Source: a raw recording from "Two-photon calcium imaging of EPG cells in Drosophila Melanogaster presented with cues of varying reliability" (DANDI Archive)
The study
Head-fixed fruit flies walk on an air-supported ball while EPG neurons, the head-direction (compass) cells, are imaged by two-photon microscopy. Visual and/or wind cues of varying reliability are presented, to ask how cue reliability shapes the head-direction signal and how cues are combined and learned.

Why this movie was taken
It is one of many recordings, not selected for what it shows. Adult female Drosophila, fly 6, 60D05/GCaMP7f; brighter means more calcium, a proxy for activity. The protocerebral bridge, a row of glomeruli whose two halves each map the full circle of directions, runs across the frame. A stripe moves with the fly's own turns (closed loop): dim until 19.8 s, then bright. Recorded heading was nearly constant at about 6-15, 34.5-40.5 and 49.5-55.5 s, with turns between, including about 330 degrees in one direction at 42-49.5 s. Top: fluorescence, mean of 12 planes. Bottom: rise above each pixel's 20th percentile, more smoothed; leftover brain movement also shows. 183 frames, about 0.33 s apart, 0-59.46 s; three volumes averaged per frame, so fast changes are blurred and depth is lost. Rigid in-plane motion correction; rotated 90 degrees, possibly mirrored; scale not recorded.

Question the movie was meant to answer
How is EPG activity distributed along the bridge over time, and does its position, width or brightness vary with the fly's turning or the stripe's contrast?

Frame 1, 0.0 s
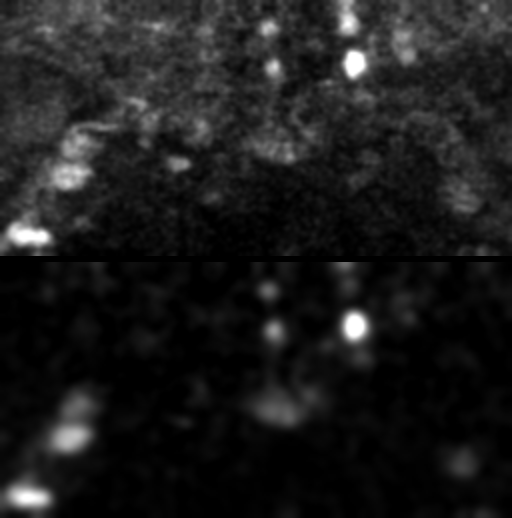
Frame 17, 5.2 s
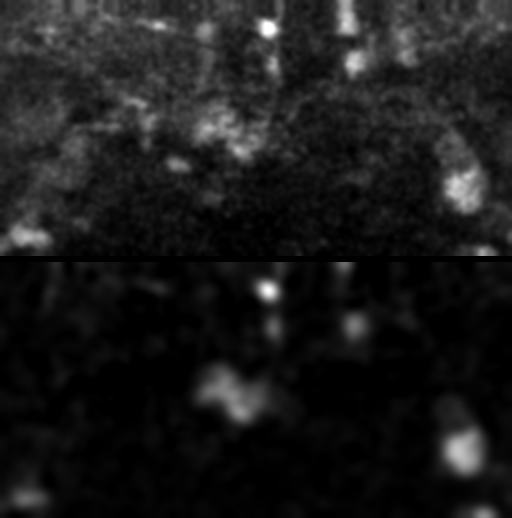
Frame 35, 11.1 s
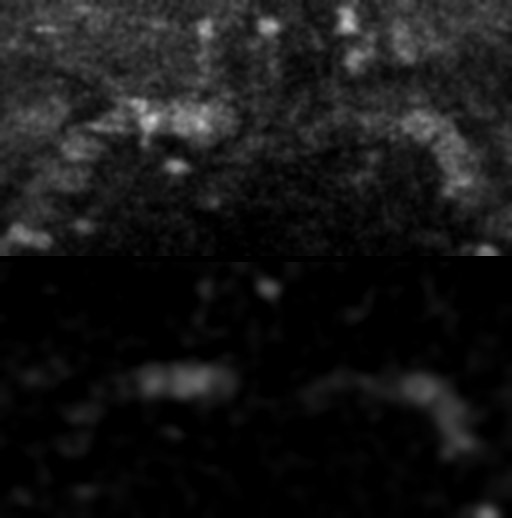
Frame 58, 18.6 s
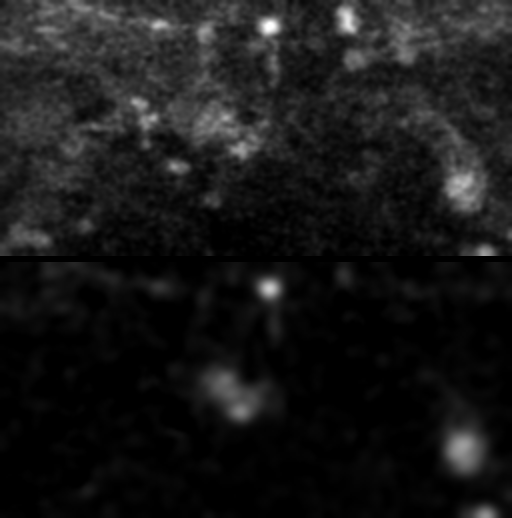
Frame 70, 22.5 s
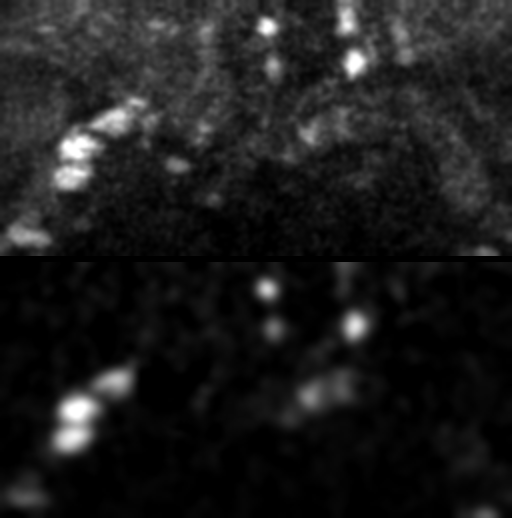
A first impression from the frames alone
A faint paired second site of activity appears when the bump is weak. Seen in frames: while both main copies are faint (about 10.5-14 s), separate weak patches appear on both arms, at places that act as partners when the bump later sits there (22.5-23.5 s). They largely disappear when the main bump brightens at 15 s; the first-arm patch is faintly back at 17 s. Appearing as a matched pair argues for a low-amplitude alternative bump rather than random background. Established: ring-attractor inhibition normally enforces one bump. Inference: low drive releases inhibition, or a weakly seen cue supports a competing heading. The 36.9-38.9 s low-drive hold does not show the same pair, so low strength alone is not enough.

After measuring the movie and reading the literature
Fly compass briefly shows faint activity opposite heading
In one of nine standstills examined, while a fly held still under a dim stripe and its compass signal dropped to about half strength, the compass cells pointing roughly the opposite way became slightly more active in both halves of the bridge for about four seconds.

EPG neurons form one bump of activity on a ring, which appears twice in the protocerebral bridge, once per arm. The first reader saw faint extra patches on both arms at about 10-14 s, while the fly held its heading near 104 degrees under a dim stripe. They are real, but occur in 1 of 9 standstills testable on both arms; the evidence that they are a second bump is marginal: circular time shifts gave 0.04, from only 27 shifts.

In absolute fluorescence, the left outer glomeruli rise from 70 to 94.5 and the right inner from 35 to 44, while the main bump falls from 153 to 106; a static cell, dark tissue and neuropil do not follow. Shifting bright frames by up to 2 px changes the patches by at most 0.9, against 18 and 8. Percentile baseline and in-plane movement are thus unlikely causes; axial movement is not excluded, since planes were averaged. Both patches reach the same scaled level, 0.17 and 0.16, 153-177 degrees from the bump.

With the patches left out of the fit, a halved bump plus a uniform rise explains about half the change; 0.066 and 0.061 remain on the two arms, against 0.05 rms misfit elsewhere. Against a second bump: the arms covary slowly (r=0.68) but only weakly after removing shared signals (r=0.33, p=0.08), and not within the window. The right arm gains little from a second hump, and the main bump keeps its usual relation to heading. Both patches also correlate with vertical shift.

Low amplitude is not sufficient. Two later standstills in the same fly reach the same amplitude, 0.48, without an opposite rise. One, at 36-39 s, has an extra patch on one arm only, so unpaired activity occurs here. In other flies, 0 of 6 two-arm standstills show it; an added 0.08 hump would have been found in 4 of the 6. Stripe contrast cannot be judged from one dim standstill.

My best account is a broad, uneven rise as inhibition relaxes (inference, about 50%); a second bump is about 20%. Mechanism is untested: no inhibitory activity or walking speed is available.

The nearest paper opened, the source, fits one bump plus a constant and discards poor fits, so this signal would be absorbed or dropped; it reports wider bumps with dimmer cues. What is left as new is a single paired rise opposite the bump. Ten searches found no report of one. It merits a test in the raw volumes and is not a finding by itself.

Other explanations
1. A small second bump (multistable ring, or a weakly supported opposite heading under the dim stripe): about 20%. For: local excess at matched phase and equal normalised height. Against: 1 of 9 standstills; circular-shift result marginal; arms do not track each other within the window; weak gain on the right arm. The main bump stays on the map used in the clip (phase plus heading 321-329 degrees, clip mean 338, vector strength 0.88), so it was not itself on a wrong heading. The needed test, predicting one arm from the other over many standstills, cannot be run on this clip.

2. The bump widens or shifts and its tail explains the patches: about 12%. For: the fit prefers a shift of 2-3 points; one bump edge falls and the other shoulder rises; the left trough also rises by 0.05. Against: troughs remain between patch and bump; the shift is allowed in the fit.

3. Baseline, movement, focus or neuropil artefact: about 8%. For: correlation with vertical shift. Against: absolute fluorescence, shift simulation, flat controls. Axial movement is not excluded, because planes were averaged.

4. Independent activity of single EPG cells or other cells labelled by 60D05: about 10%. For: one-arm events at 36-39 s and in fly 5. Against: matched phase and level on both arms at 10-14 s.

Dim stripe as cause: not testable with one dim standstill in this fly.

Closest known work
Nearest, opened: PMC12321575 (passages read): same flies and method; a dimmer cue gives a wider bump, modelled as weaker ER inhibition. Differs: time-averaged width, single-bump fit, no opposite site. Left as new: only the paired rise opposite the bump, in one standstill.
PMC9286743 (passages read): ring-attractor model; for large shifts the bump first appears at the new site, then vanishes at the old one, with similar effects cited from Seelig and Jayaraman 2015 and Kim et al. 2017. Differs: induced by stimulation, ends in a jump; here no jump.
PMC5440168 (passages read): EPG activity forms one bump per bridge half. Differs: no second site in the passages read.
PMC9584540 (passages read): theory of one- and two-bump rings; calls the fly ring single-bump. Differs: theory only.
PMC13450861 (passage read): model with opposite neurons weakly or negatively correlated. Differs: model, fluctuation scale.
PMC10881393 (passages read): excludes standing flies from phase analyses; no second site found in those passages.
PMC10705278 (abstract opening seen in search, not opened): about 180 degree inversion by calcium spikes in another central complex class. Differs: not EPG.

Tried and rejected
Percentile-baseline artefact: rejected by absolute fluorescence. In-plane movement: rejected by shift simulation (at most 0.9 against 18.3 and 7.9). Uniform offset alone: with both patches left out, residuals of 0.066 and 0.061 remain, against 0.05 rms misfit elsewhere; an earlier fit including the patches had given a larger offset, 0.094, and smaller residuals. Main bump on a wrong map: it is on its usual offset. Weakness alone: two equally weak standstills lack it. An automatic fixed-angle detector flagged only 2 scattered frames in the main movie although the patches are visible, so its nulls were not used. The hold-by-hold test finds the known case, and an added 0.08 hump is found in 4 of 6 other two-arm standstills.

Data processing: mean over 12 planes and three volumes per frame could mix structures in depth and hide axial movement, but three-volume blur (0.33 s) cannot make a 4 s rise. The clip excerpt sets the percentile baseline and scaling; the absolute values do not depend on it. Display rounding and the 60 s excerpt remain.

Ten searches for a second EPG site gave none.

